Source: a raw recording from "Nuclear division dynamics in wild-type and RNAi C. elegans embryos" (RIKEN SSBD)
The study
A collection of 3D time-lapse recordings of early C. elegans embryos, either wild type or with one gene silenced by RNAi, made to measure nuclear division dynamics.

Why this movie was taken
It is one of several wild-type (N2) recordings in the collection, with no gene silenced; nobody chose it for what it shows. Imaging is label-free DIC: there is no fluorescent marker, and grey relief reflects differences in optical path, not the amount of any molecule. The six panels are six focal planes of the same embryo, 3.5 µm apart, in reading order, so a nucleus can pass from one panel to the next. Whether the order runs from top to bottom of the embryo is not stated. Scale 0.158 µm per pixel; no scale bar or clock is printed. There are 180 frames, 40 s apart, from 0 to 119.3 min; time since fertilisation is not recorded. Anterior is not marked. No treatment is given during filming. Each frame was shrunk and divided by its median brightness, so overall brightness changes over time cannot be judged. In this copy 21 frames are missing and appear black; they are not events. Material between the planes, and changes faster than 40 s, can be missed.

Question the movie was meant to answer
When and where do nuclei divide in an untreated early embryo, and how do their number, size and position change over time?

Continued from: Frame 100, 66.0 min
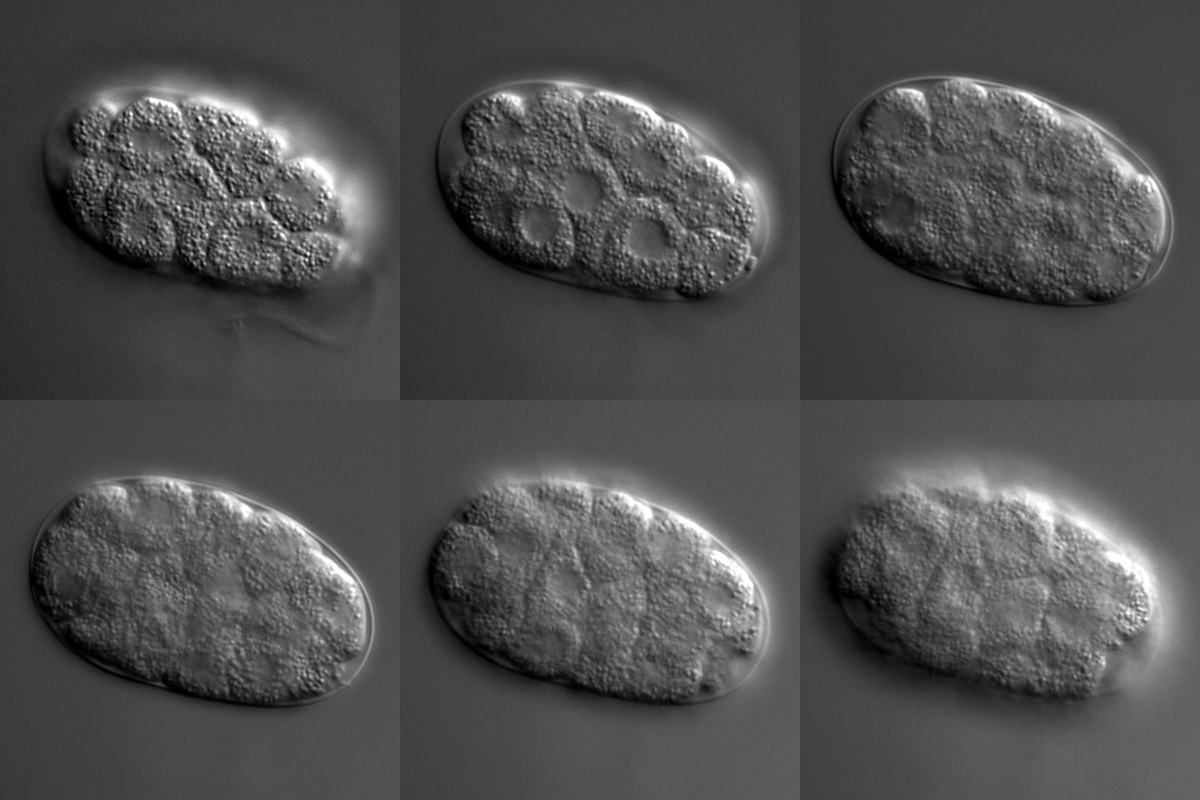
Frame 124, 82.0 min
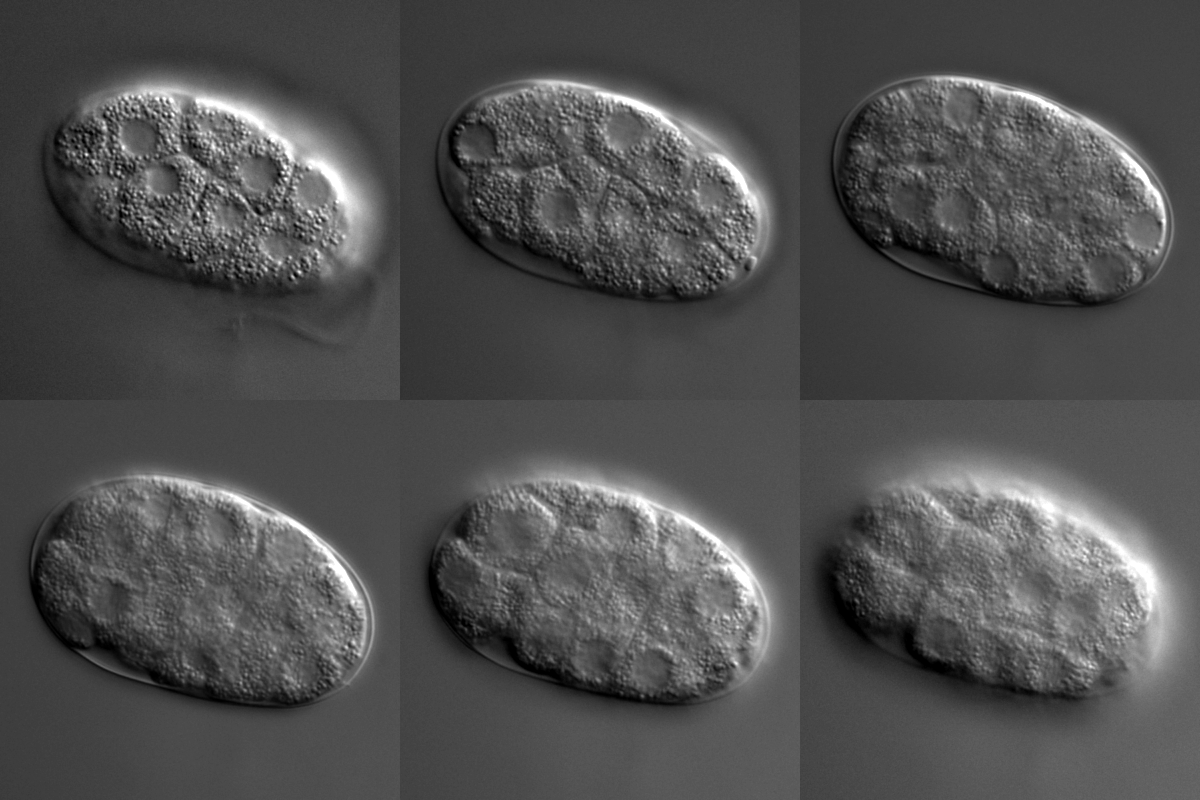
The MS lineage has divided again, P3 has split, and the E daughters hold back and probably begin to ingress, the first step of gastrulation. AB nuclei re-form by 71.3 min and are large and sharp at 82.0, so AB is in interphase and its next round has not visibly begun.

Between 66.7 and 68.0 min P3 gives a small rounded cell beside the posterior E daughter, probably germline P4, and an oval cell about three planes deeper, probably D.

The central and anterior ventral nuclei, probably MSp and MSa, stay outlined to 71.3 min, broaden by 74.0 and are lost by 75.3. Rounded cells and clefts appear by 76.6 and nuclei return by 79.3, about 20 min after MS cleaved.

The posterior ventral nucleus, probably Ea's, is still visible in the second plane but becomes clearest in the third, beside its sister's by 80–82 min, so it has sunk less than a plane or so. Nearby cells have drawn away from the shell. This gap outlasts MS rounding, favouring early ingression, although repacking could contribute. In other work, E daughters take 40–42 min to divide against 22–24 for MS daughters (PMC4152275), and ingression starts at the 26-cell stage (PMC3583717). Assuming C has divided, 16 AB, four MS, two E, two C, D and P4 make 26 here, an inferred total.

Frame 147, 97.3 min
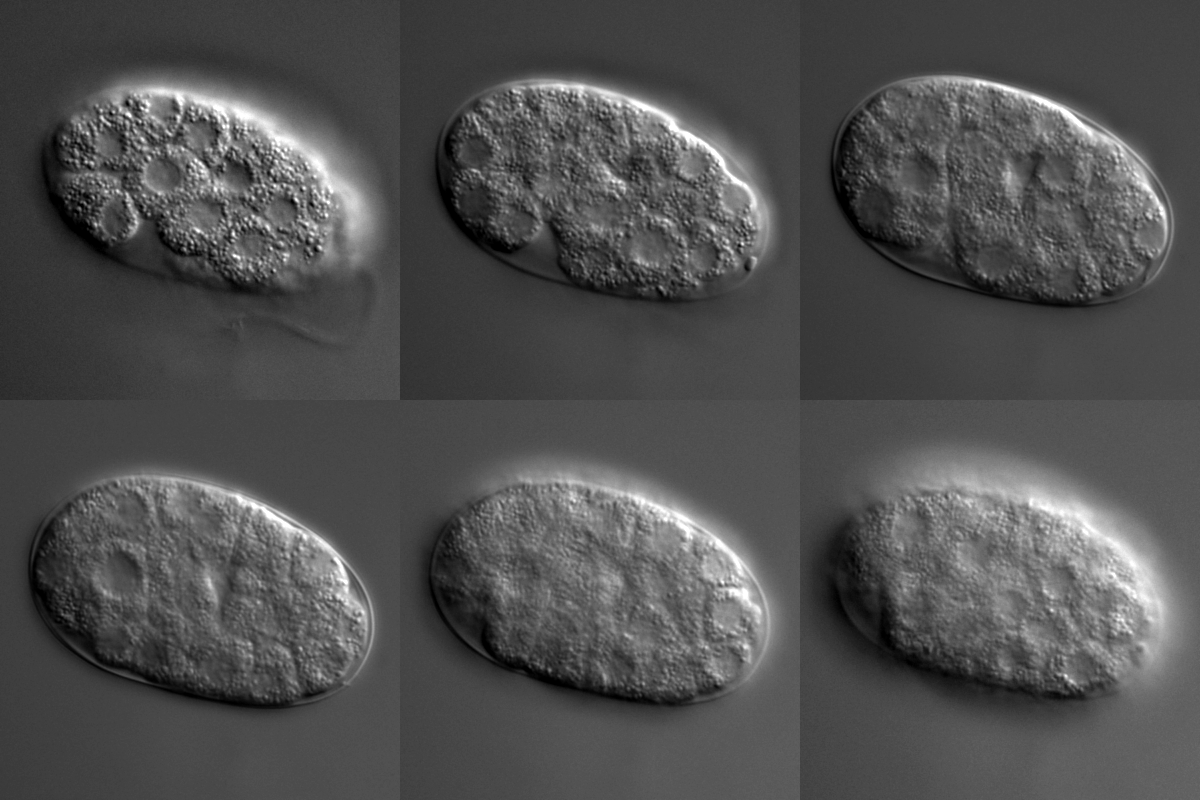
The AB lineage has completed most of its next synchronous round, probably moving from 16 cells toward 32, while the MS granddaughters stay in interphase. Before it, two deep posterior-dorsal nuclei, probably Ca and Cp, break down together around 84 min; their cells round up and cleave, and small nuclei return by 86.7, about 26 min after C's breakdown. Dorsal near AB nuclei are sharp at 84.6 min, blur by 87.3 and are largely lost by 89.3, when rounded lobes and clefts appear, first posteriorly and then anteriorly by 92.0. Smaller nuclei have returned in several daughters by 97.3. This AB cycle took about 23–24 min against 17–18, so the cycle is lengthening. Three nuclei in the central ventral row persist throughout, supporting their MS identity.

A ventral gap opens by 89.3 min between the MS block and a rounded posterior cell, probably P4, then widens into a deep notch. Ea's nucleus is clearest in the third plane to 94.6 and the fourth at 96.0, strengthening the case for ingression, though repacking contributes and no covering cells have closed over. It loses its outline by 97.3, about 42 min after E's own breakdown, while Ep's stays sharp, so Ea has probably entered mitosis first. A smooth streak ahead of Ea lies between cells, so it is probably a fluid space, the small blastocoel, rather than a spindle. The total probably exceeds 40 cells, but crowding prevents a count.

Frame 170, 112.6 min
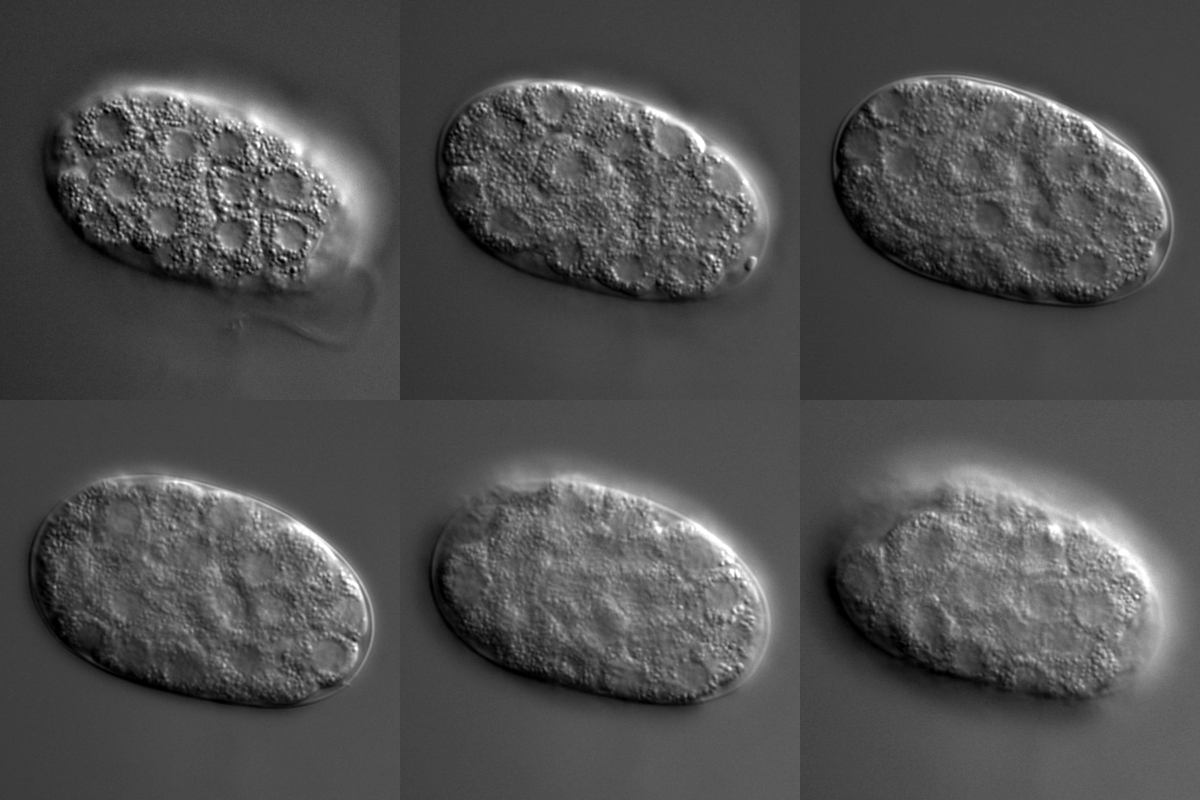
The MS granddaughters and both E daughters have divided, and cells around the ventral gap have closed over the inside of the embryo, much as expected for gastrulation. The first ventral-row nuclei are lost by 98.6–100.0 min and the most posterior one only by 102.6. By 102.6 the anterior ventral cells are rounded and separated by clefts, and smaller nuclei have returned by 105.3. This MS cycle lasted about 24–27 min against 20 before, so it too is lengthening.

Inside, Ea bends by 98.6 min and two cells occupy its place by 100.0, with a nucleus in each by 105.3. Ep's nucleus, behind it in the fourth plane, fades between 98.6 and 102.0, about three minutes after Ea's, so the sisters divide in sequence within the embryo.

The gap is still wide at 100.0 min. A rounded cell, probably an MS descendant, then bulges into it toward the posterior cell; the notch shrinks by 105.3, is about half its widest extent near 109 and the margin is nearly continuous by 112.6. Post-mitotic spreading and adhesion probably finish the sealing, which strengthens the case for E ingression over simple repacking. Many near AB nuclei remain outlined, so their next round has not visibly begun.

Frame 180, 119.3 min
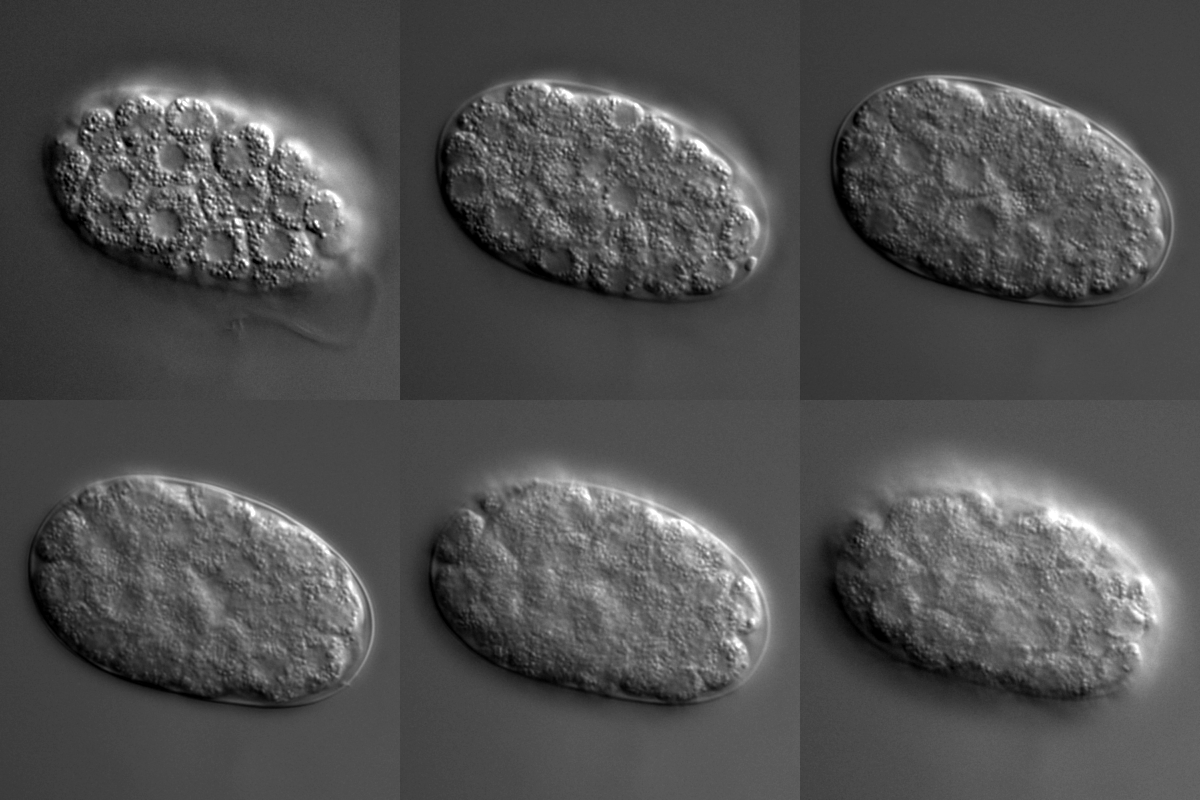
The AB lineage is in its next synchronous round, probably moving from 32 cells toward 64. On the deep face, a posterior-dorsal cell swells and rounds by 114.0 min, and clefts set off a lobe by 116.0. It could be a C descendant instead. Near dorsal and anterior nuclei fade later, and by 119.3 most are replaced by a scalloped rim of small, rounded cells, as expected from mitotic rounding and actomyosin furrowing. Not every cleavage is proven complete. The previous round peaked around 89–92 min, so this AB cycle lasted about 27 min against 23–24, continuing the lengthening.

Several ventral near nuclei and two internal ones stay round and outlined, fitting MS and probably E descendants still in interphase, so lineages keep separate clocks. The wide ventral notch does not return during this cell rounding, which suggests that the closure is stable and further supports ingression. Crowding still prevents a total count.

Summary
The embryo cleaves inside a fixed shell, using cell polarity and lineage-specific clocks to turn one cell into many smaller, different ones. Paired pronuclei (0 min) lose their envelopes by 2.7 min, and cleavage yields larger AB and smaller P1 by 6.7 min. AB cleaves at 18–20 min, P1 about three minutes later, giving the four-cell diamond (24.7 min). AB daughters enter mitosis at 30–31 min, skewing as they divide; EMS follows at 36–37 min and P2 by 42.7 min. Later AB rounds begin near 46, 64, 88 and 114–119 min; MS rounds near 54, 75 and 99–102; C near 58 and 84; P3 near 65. The E daughters, born near 56 min, sink from about 80 min and divide inside near 97 and 100; a ventral gap opens at 89 min and is nearly closed by 112.6, consistent with gastrulation. From other work, PAR proteins set the early asymmetries, and spindles position actomyosin furrows. DIC shows the resulting nuclei and shapes, not these molecules.

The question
This movie answers it partly: clearly to about twelve cells, selectively later. Nuclei divide first along the head-tail axis (2.7–6.7 min), then AB before P1 (17–22 min), ABa and ABp together roughly along depth (30–34 min), EMS lengthwise (36–37.3 min), and P2 at the posterior (38–42.7 min). Recognisable nuclei rise from two pronuclei to two, four (24.7 min), eight (44–46 min) and about twelve (53.3 min); lineage tracing suggests 26 cells at 82 min. Each nucleus swells through interphase, yet generations become smaller: about 10.5 µm across in the pronuclei and AB, 8–9 in ABa and ABp, 7–8, 5–6.5, 4.5–5 and finally about 4 µm at 112.6 min. They spread from mid-embryo to most of the periphery, with the E nuclei inside. After 58 min, crowding, faint deep nuclei, 40-s sampling and missing frames prevent full counts; late C, D and P4 descendants stay unresolved.

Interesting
1. The cell mass rolls about its long axis at about 39–46 min while shell and polar body stay put; near and deep faces shear by about 4.5 µm in four minutes. Skewed packing or P2 division may convert left–right torque into rotation. The roll is well supported; its cause is a guess. Test by membrane tracking in uncompressed embryos, and by inhibiting P2 division or chiral cortical flow.

2. AB–P2 and AB–EMS contacts reverse curvature without division between 24.7 and 28.7 min, and EMS bulges back by 32.7 min. Cell tension may track cycle phase: in shell-free embryos it rises through the cycle, most in AB daughters and EMS (PMC12236823). I am moderately sure, since tilted contacts could mimic some of this. Test with 3D membrane imaging, labelled myosin and laser cuts inside the shell.

3. AB cycles lengthen from about 15 to 27 min and MS cycles from about 18 to 24–27 min as nuclei shrink, but the E daughters wait about 42 min. Cycle length scales with cell volume in AB and MS, with much weaker scaling in E (PMC4309120), and the E delay depends on WEE-1.1 (PMC4152275), so size and a lineage timer may both act. The trend is secure; later identities are less so. Test with PCNA reporters in embryos of altered size, with and without wee-1.1.

